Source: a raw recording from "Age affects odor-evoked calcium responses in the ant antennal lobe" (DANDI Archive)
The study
The authors image calcium in the antennal lobe of living clonal raider ants (Ooceraea biroi) given general odorants, alarm pheromones or paraffin oil solvent, and ask whether odour coding differs between young, nurse-like ants (about two weeks) and older, forager-like ants (about two months).

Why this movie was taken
It is one recording of many across ants, odours and two concentrations (3% and 48%), not chosen for what it shows. An 18-day-old line B worker (ie1-DsRed, ObirOrco-QF2, 15xQUAS-GCaMP6s) is given 48% 3-hexanone, a general odorant, triggered from 2.4 to 7.4 s. GCaMP6s reports calcium in Orco-positive olfactory sensory axons in the glomeruli. Two-photon, right antennal lobe; up is lateral, right is anterior. Top row: mean of 4 planes 25-70 µm deep; bottom row: mean of 4 planes 85-130 µm deep; glomeruli outside these are missed. Left: fluorescence, contrast set per row. Right: dF/F against the first 3 volumes (dark grey none, brighter a rise, black a fall). 40 volumes, 1.21 s apart, 0-47.18 s; 0.385 µm pixels. Planes are aligned only in x and y: depth shifts can cause flicker or lobe-wide bright and dark mottling, and bleaching slow dimming; neither is corrected.

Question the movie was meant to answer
Does calcium in this young ant's glomeruli change around the 3-hexanone stimulus, and if so where, when and for how long?

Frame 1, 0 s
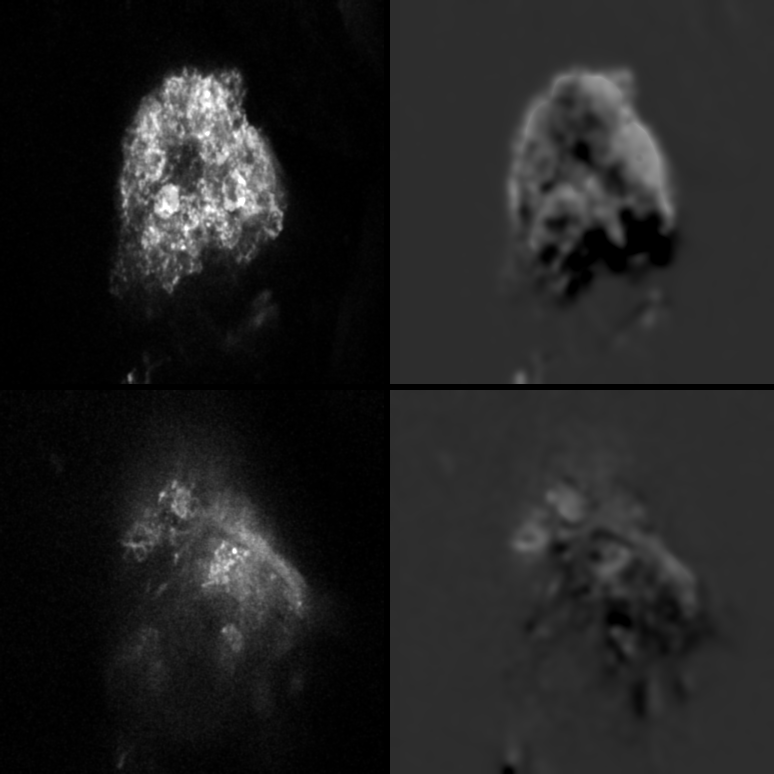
The Orco-positive olfactory sensory neurons are at rest, with the odour still 2.4 s away. Their cell bodies lie in the antenna, and their axons end in the antennal lobe. In insects generally, neurons expressing the same receptor converge on one glomerulus, where they excite projection neurons and local interneurons; clonal raider ants have about 500 glomeruli. When an odorant opens Or-Orco channels, spikes reach the terminals and voltage-gated calcium entry should brighten GCaMP6s. 3-Hexanone therefore tests which receptor channels this young worker recruits and for how long; the postsynaptic cells carry no indicator.

Superficially, the terminals form a dense mosaic of small glomeruli, with a few brighter ones that may have more axons, more indicator or higher resting calcium. The deeper slab shows sparser, separate glomeruli and a band along the anterior side, probably axons running in a tract.

The dF/F map is already uneven: the lateral and anterior margins are raised and the anteromedial part of the superficial cluster is strongly lowered. Because this volume belongs to its own baseline and precedes the odour, such paired edges most likely reflect tissue movement between the first volumes. They are not an odour response, and later changes at these borders will need caution.

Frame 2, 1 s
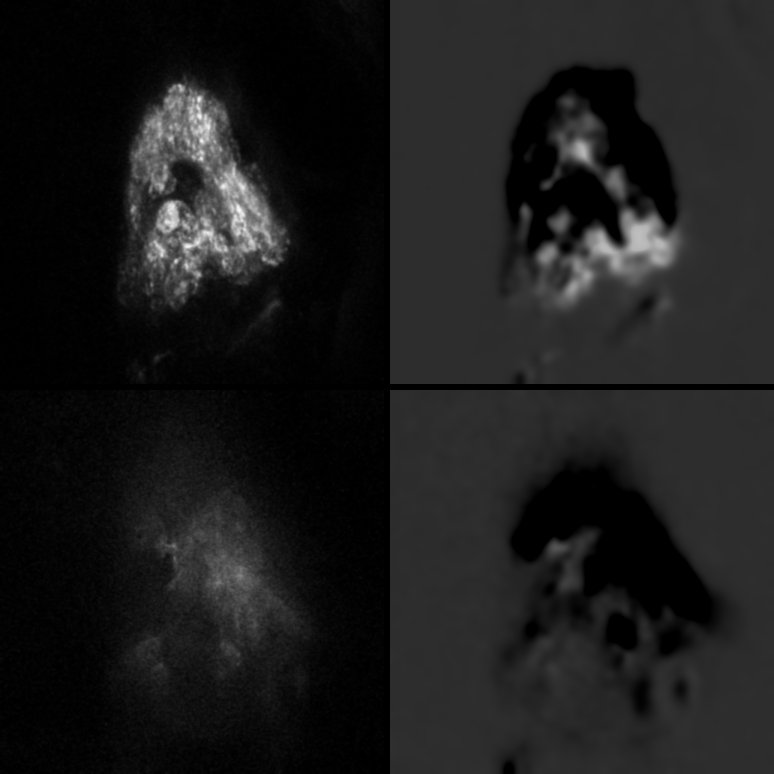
The sensory axons are still unstimulated, with the odour 1.2 s away; what changed is probably the brain's position, not its calcium. The superficial glomerular mosaic is replaced by a narrower cluster with more streaked, fibre-like texture and a larger axon-free gap beside the same bright glomerulus, and the glomerulus and gap have both slid about 7 µm medially. In the deeper slab, the lateral and central glomeruli and the anterior axon band fade together, while two faint medial glomeruli remain.

Calcium falling in silent axons could not redraw or move these outlines. More likely the lobe slid medially and rose toward the objective, so both slabs now cut deeper tissue, perhaps through a muscle contraction or haemolymph pumping in the living ant.

The dF/F map supports this: the anteromedial edge has flipped from strongly lowered to raised, and the lateral and anterior margins from raised to lowered. The baseline therefore blends different depths, so a real 3-hexanone response must appear in a glomerulus recognisable before and after, with its neighbours steady.

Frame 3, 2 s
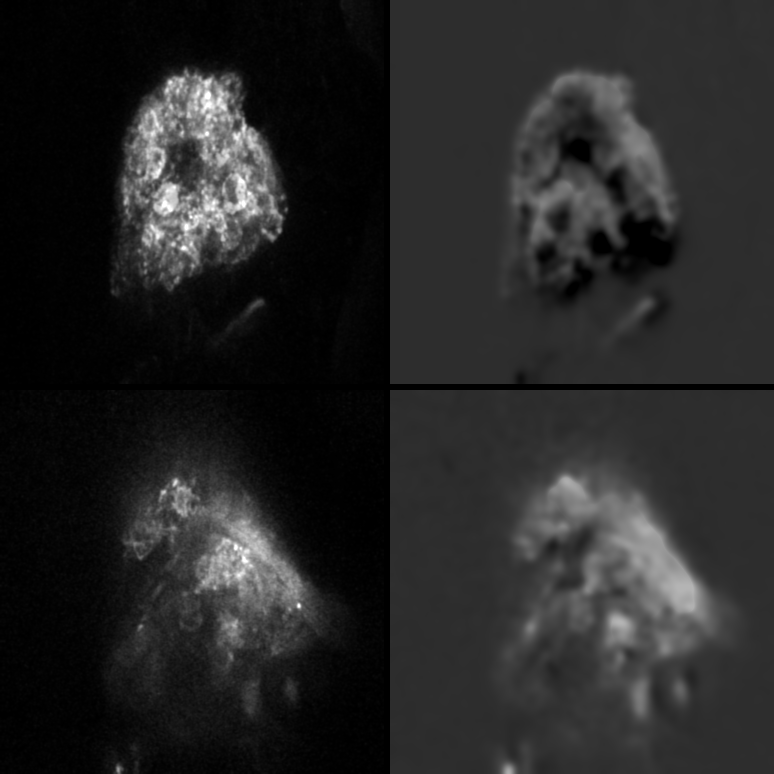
The lobe has probably settled back to about its starting depth, and no odour response can be recognised yet. Superficially, the terminals again form a broad mosaic of small glomeruli, and the axon-free gap has narrowed beside the same bright glomerulus. In the deeper slab, the lateral and central glomeruli and the anterior axon band reappear together.

The trigger falls at about this volume, but odour-evoked calcium is a poor explanation: the restored outlines and the dF/F pattern, with lateral and anterior margins raised and the anteromedial edge lowered, resemble the pre-odour state at 0 s. Much of the deep "rise" comes from a baseline that includes the displaced volume at 1 s.

This return strengthens the movement reading. A brief muscle contraction or a pumping cycle would fit, though neither is visible here, and either could recur during the odour. The baseline is now complete but mixed, so a steady lobe at this depth will read as mildly raised; a 3-hexanone response must exceed that in particular glomeruli.

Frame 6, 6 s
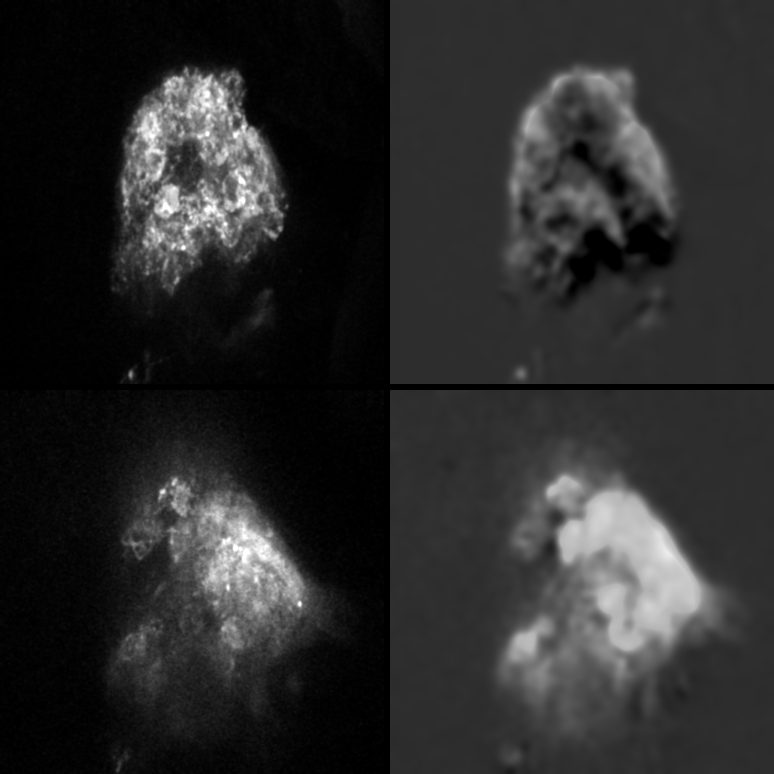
Deep sensory terminals have begun to respond to 3-hexanone. At the first volume after the trigger, the deep slab has mostly dimmed since 2 s, with a raised strip only along the anterior margin; the faint deep medial glomeruli vanish there, so this first step is a small shift in depth. At 5 s, 2.4 s after the trigger, the central terminals, the patch beside the lateral glomeruli and the posteromedial terminals all brighten together. By 6 s the posteromedial terminals have doubled from their resting level, the patch is up by about 80% and the central group by about half. Odour must reach the antenna, spikes must load the terminals with calcium and GCaMP6s must accumulate signal, which fits this delay and gradual climb.

Drift is a poor explanation for the climb itself, because outlines in both slabs stay in place from 4 to 6 s. The response is also selective: the more posterior lateral glomerulus stays within a few percent of rest and the anterior one rises only about 20%. The superficial mosaic changes little, although glomeruli at its posterior margin are up by about 20%. In another recording from this same ant with the same odour, the same deep regions brighten from the same volume.

The anterior band, which I called a tract, now looks broad and punctate and may include glomeruli.

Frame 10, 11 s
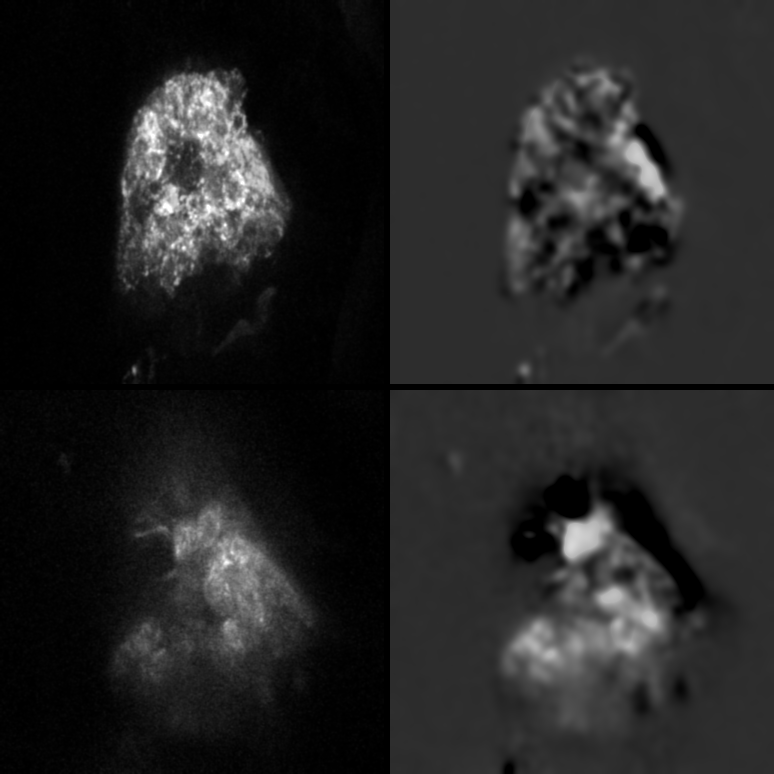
Calcium in the deep sensory terminals kept building past odour offset, then sudden movement interrupted the view. The rise spreads through the central glomeruli and is greatest at about 10 s, more than 2 s after the 7.4 s trigger end: about 75% above rest in the central group and about 150% in the posteromedial terminals and the patch beside the lateral glomeruli. Outlines in both slabs hold still meanwhile and the more posterior lateral glomerulus stays within 10% of rest, so calcium explains this growth better than drift. Superficial terminals are recruited too, but weakly: glomeruli along the posterior margin rise by about 65% and a few laterally by about 30%, while the familiar bright glomerulus hardly changes. Lingering odour, continued firing or slow calcium clearance could carry the rise past offset.

At 11 s the lateral glomeruli vanish, the anterior edge retracts and medial glomeruli reappear, much as at 1 s. Calcium clearance would dim terminals in place, so the lobe has probably risen again, although superficially only the anterior edge is strongly altered.

The posteromedial terminals and the patch are still about 80% above rest in this displaced volume, whereas displacement at 1 s left both over 20% below it. The positions are not identical, but calcium probably remains high in these terminals.

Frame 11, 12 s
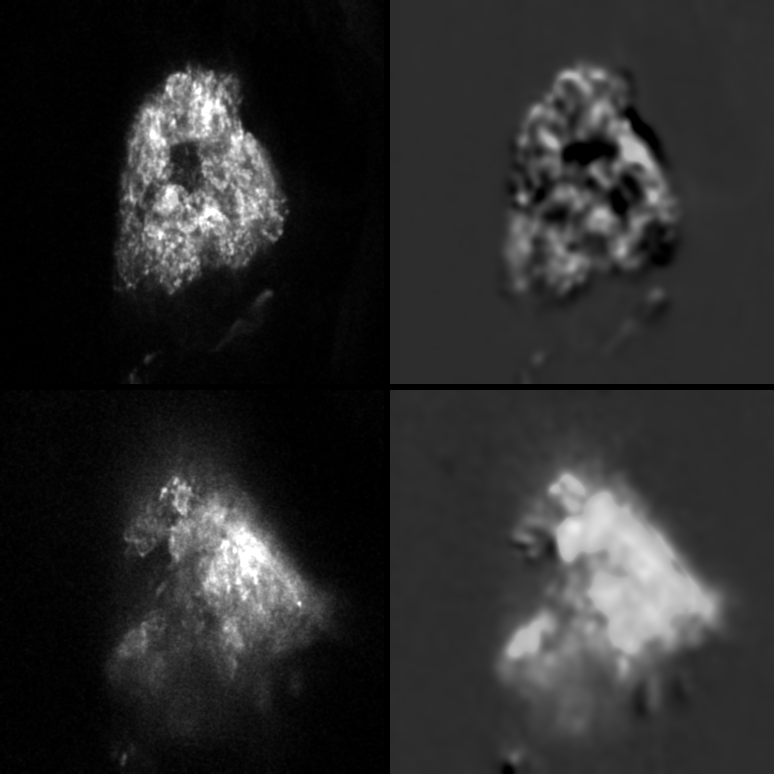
Movement of the lobe back toward its earlier depth, rather than a second odour response, explains the sudden deep brightening, and it brings back into view a 3-hexanone response that is only starting to fade. Within one volume, the missing lateral glomeruli reappear and the anterior band refills to its edge. Their loss at 11 s was therefore mostly displacement, as calcium clearance would not be undone this abruptly and over so many terminals about 5 s after the trigger ended.

Calcium is still high in many sensory terminals. The rise is nearly continuous from the anterior band through the central glomeruli. The posteromedial terminals and the patch beside the lateral glomeruli remain about 120% above rest, a little under their level at 10 s, as slow clearance would give. The more posterior lateral glomerulus, recognisable again, reads close to baseline, so the persistence belongs to a subset of receptor channels.

The return is incomplete: superficially, the axon-free gap has darkened and the anterior edge remains indented. Tilt, or movement between sampling the two slabs, could explain this mismatch, so the exact size of the rise is uncertain, but its presence is not.

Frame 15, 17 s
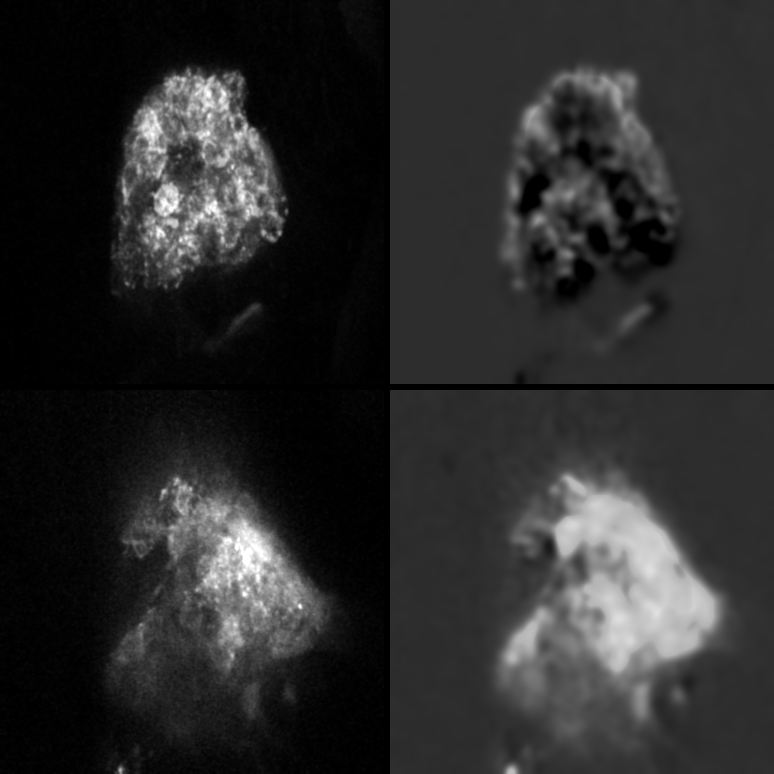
The deep sensory terminals are clearing calcium slowly, and almost 10 s after the trigger ended they still carry much of the response. Through 12 to 17 s the posteromedial terminals and the patch beside the lateral glomeruli ease down to about 95-100% above rest, having lost about a third of their peak, while the central group stays about 50-60% above rest. At 17 s the lobe lies close to where it was at 2 s, when these terminals were within about 15% of rest, so position alone cannot account for what remains.

Movement rides on this decline. The anterior tissue edge retracts at 15 s, and at 17 s the rise abruptly spreads anteromedially as that edge moves outward; terminals there more than double their excess in one volume, which is displacement rather than new calcium. Superficially, the texture alternates between streaky (12 and 15 s) and separate glomeruli (13, 16 and 17 s), and the axon-free gap partly refills beside the same bright glomerulus, so the lobe is probably rocking in depth or tilt.

Lingering odour or continued firing could sustain the calcium; slow GCaMP6s decay alone is less likely after so long.

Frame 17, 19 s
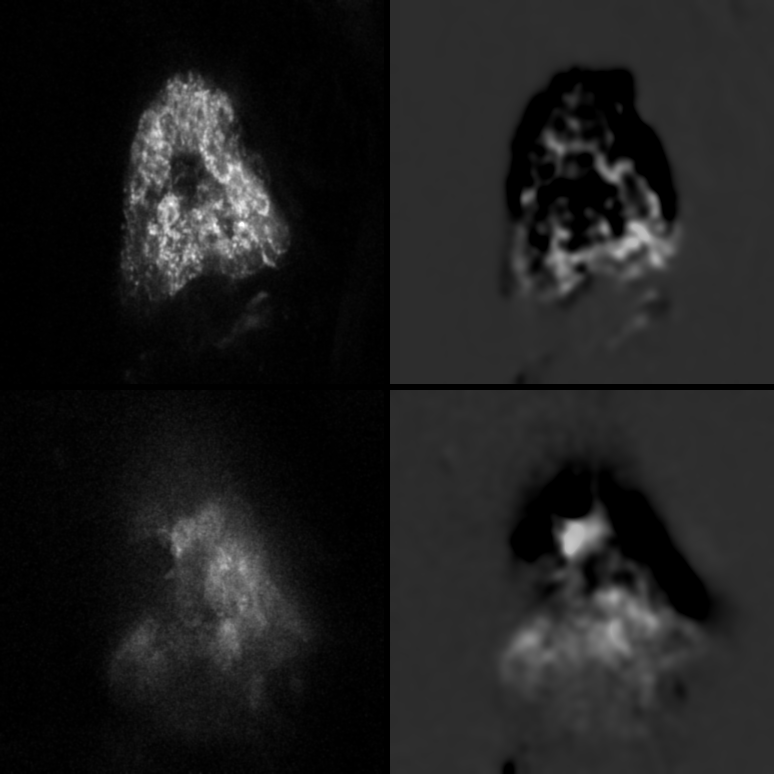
The antennal lobe has probably jumped in depth again, toward the objective, so the collapse of the deep rise at 19 s cannot be read as sensory axons suddenly clearing calcium. Within one volume the lateral glomeruli disappear and the anterior band falls below baseline. The superficial cluster narrows and turns streaky, its familiar bright glomerulus shrinks and slides about 4 µm medially, and its anteromedial edge flips from lowered to raised. This resembles the pre-odour displacement at 1 s, and unlike at 11 s it clearly affects both slabs. Recurrence before and after the odour suggests spontaneous body movement, perhaps muscle contraction or pumping, rather than a reaction to 3-hexanone.

At 18 s, before the jump, the superficial outline held and the deep rise had fallen to about half its peak: the posteromedial terminals and the patch beside the lateral glomeruli were about 80% above rest, the central group about 45%. That gradual fall fits calcium decay.

During the jump the patch and the posteromedial terminals stay 40-50% above rest, although the displacement at 1 s left both over 20% below. The two positions differ somewhat, but residual calcium is the likelier reason.

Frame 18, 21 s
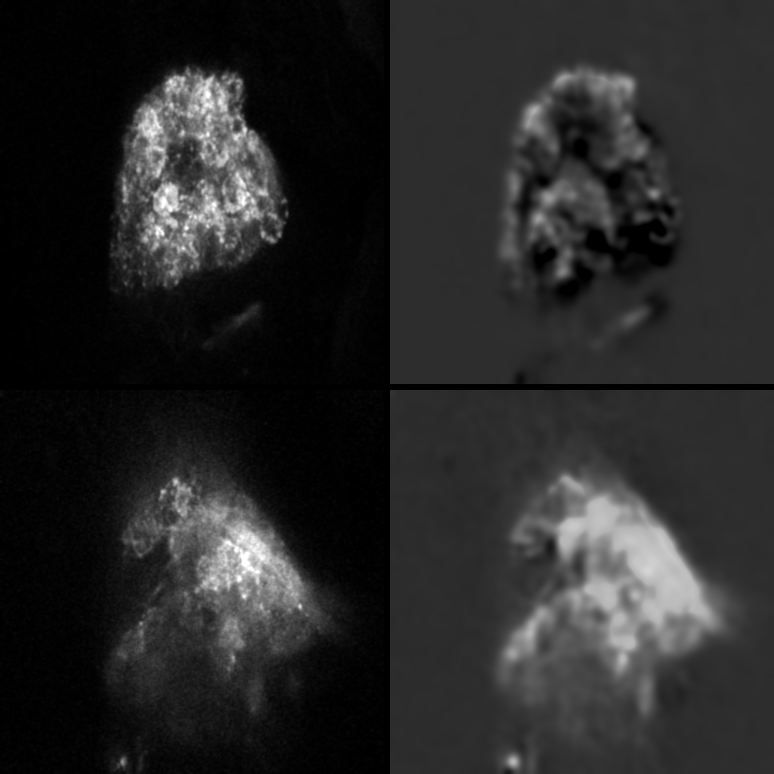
The antennal lobe has probably dropped back from the objective, uncovering sensory terminals that still hold calcium from the 3-hexanone response. Within one volume the lateral glomeruli reappear and the anterior band refills to a sharp edge. Superficially, the glomerular mosaic broadens and its anteromedial edge flips back to lowered. A second 3-hexanone response about 13 s after the trigger ended is unlikely, because calcium entry could not redraw outlines in both slabs.

The lobe has returned almost to its position at 18 s. The anterior band is as bright as it was then, and the central group is hardly changed, so the drop at 19 s removed nothing from these axons. The patch beside the lateral glomeruli and the posteromedial terminals are each about 70% above rest, slightly below their level at 18 s. They have therefore continued a slow decline across the jump, which strengthens the case for residual calcium in them.

The lateral glomeruli rise only weakly, mainly along their rims, as shifted edges would.

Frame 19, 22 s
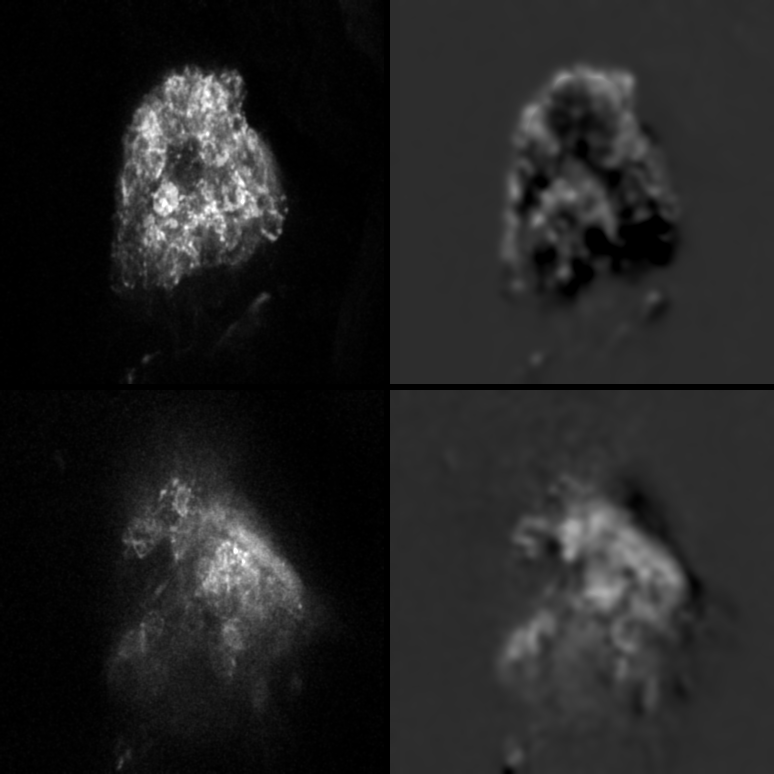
The deep part of the antennal lobe has probably shifted slightly, which would account for much of the drop in the deep rise. The anterior tissue edge has moved inward, leaving a strip below baseline where sensory axons were bright one volume ago. Beneath the superficial cluster, a fibre-like structure thins and shortens while another appears posteriorly, so depth or tilt has changed even though the cluster keeps its outline. Unlike at 11 and 19 s, the lateral glomeruli stay in place, so this shift is smaller.

Calcium clearance probably explains little of so broad a loss within 1.2 s, because these terminals had been dimming only slowly. The patch beside the lateral glomeruli, a central group and the posteromedial terminals remain raised at reduced strength. The patch and posteromedial terminals are about 35% above rest. At 0 s, when the anterior band also sat below its resting average, they were slightly under rest. They therefore probably still hold residual calcium about 15 s after the trigger ended, even in a position that makes the deep slab look dim.

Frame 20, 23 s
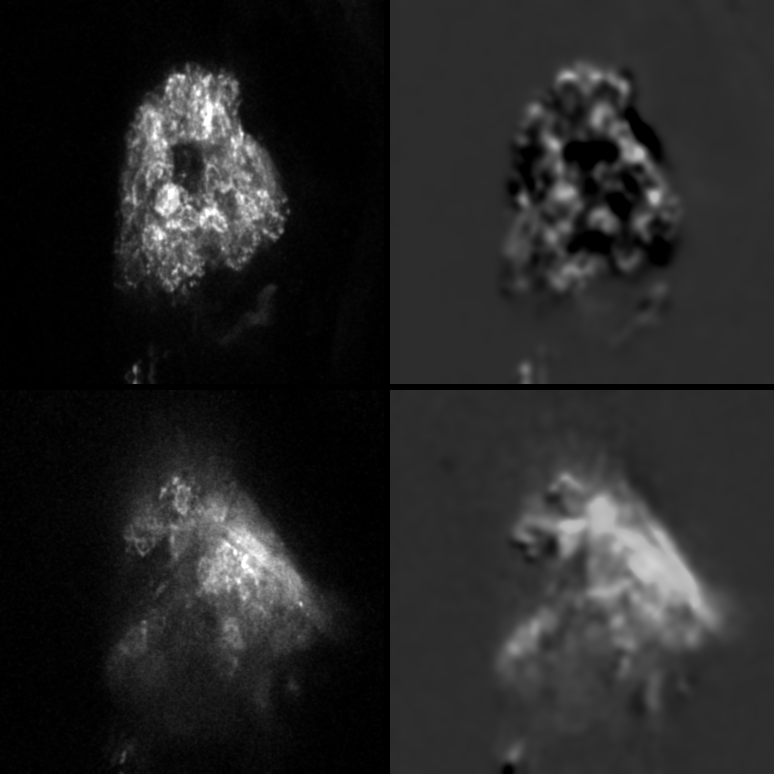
The antennal lobe has probably tilted or deformed into much the same position as at 12 s, and the comparison shows that the sensory axons have cleared over half of their calcium signal. As at 12 s, the superficial axon-free gap opens, the mosaic turns streaky and its dF/F breaks into mottling. Yet the deep rise is much weaker: the patch beside the lateral glomeruli has gone from about 120% to 50% above rest, the posteromedial terminals from about 120% to 45%, and the central group from about 70% to 35%. With position nearly matched, decay of the 3-hexanone response over these 11 s is the best explanation.

The brightening since 22 s is movement. The anterior tissue edge moves outward again, and the band's rise returns as long, straight streaks parallel to that edge, which look more like axon bundles than round glomeruli and partly revive my tract reading. A rebound in odour-evoked calcium would not also reshape the superficial cluster.

The lateral glomeruli stay in place with paired bright and dark rims, indicating small shifts.

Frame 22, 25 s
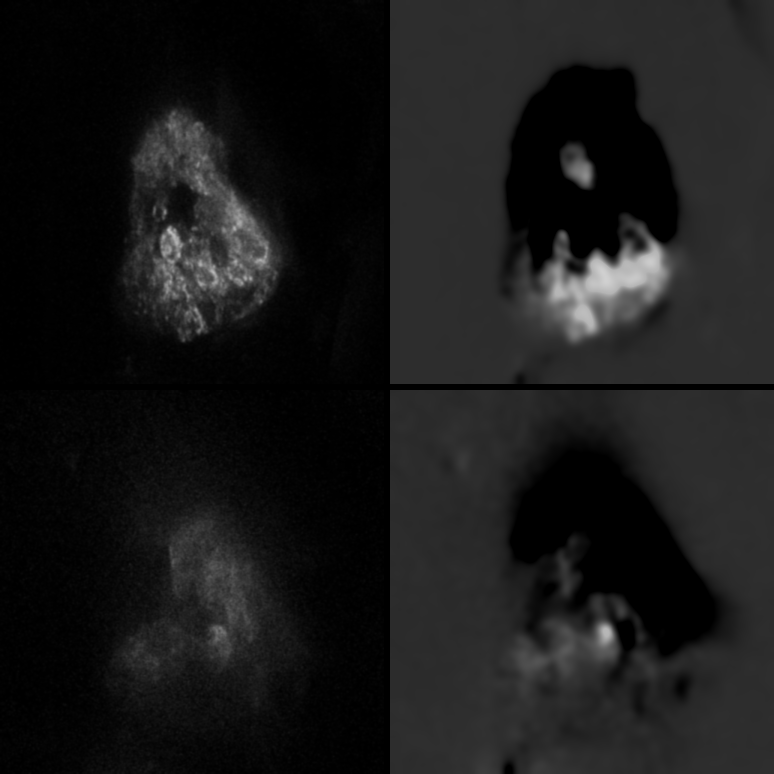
The whole antennal lobe has lurched, so the near-total fall in dF/F is displacement rather than sensory axons clearing calcium. One volume earlier, at 24 s, the superficial glomeruli had sharpened again and the deep band had become more punctate, as if the tilt were easing. Then the familiar bright glomerulus and the axon-free gap jump about 17 µm medially together. Both slabs dim, the lateral glomeruli and anterior band vanish, and dF/F rises where terminals enter previously empty space, including the gap's old site.

The superficial glomeruli now look like hollow rings, probably because deeper sections cut through their middles. In honeybees, sensory axons end mainly in the outer part of each glomerulus (PMC4148592), which would fit. The lobe has therefore probably risen as well as slid, perhaps during a strong muscle contraction.

At 24 s the lobe lay close to its position at 2 s, and the posteromedial terminals were still about 55% above rest and the patch beside the lateral glomeruli about 40%, against 5-10% at 2 s. A minority of the 3-hexanone response therefore probably remained just before the lurch. Calcium cannot be scored in the lurched volume itself.

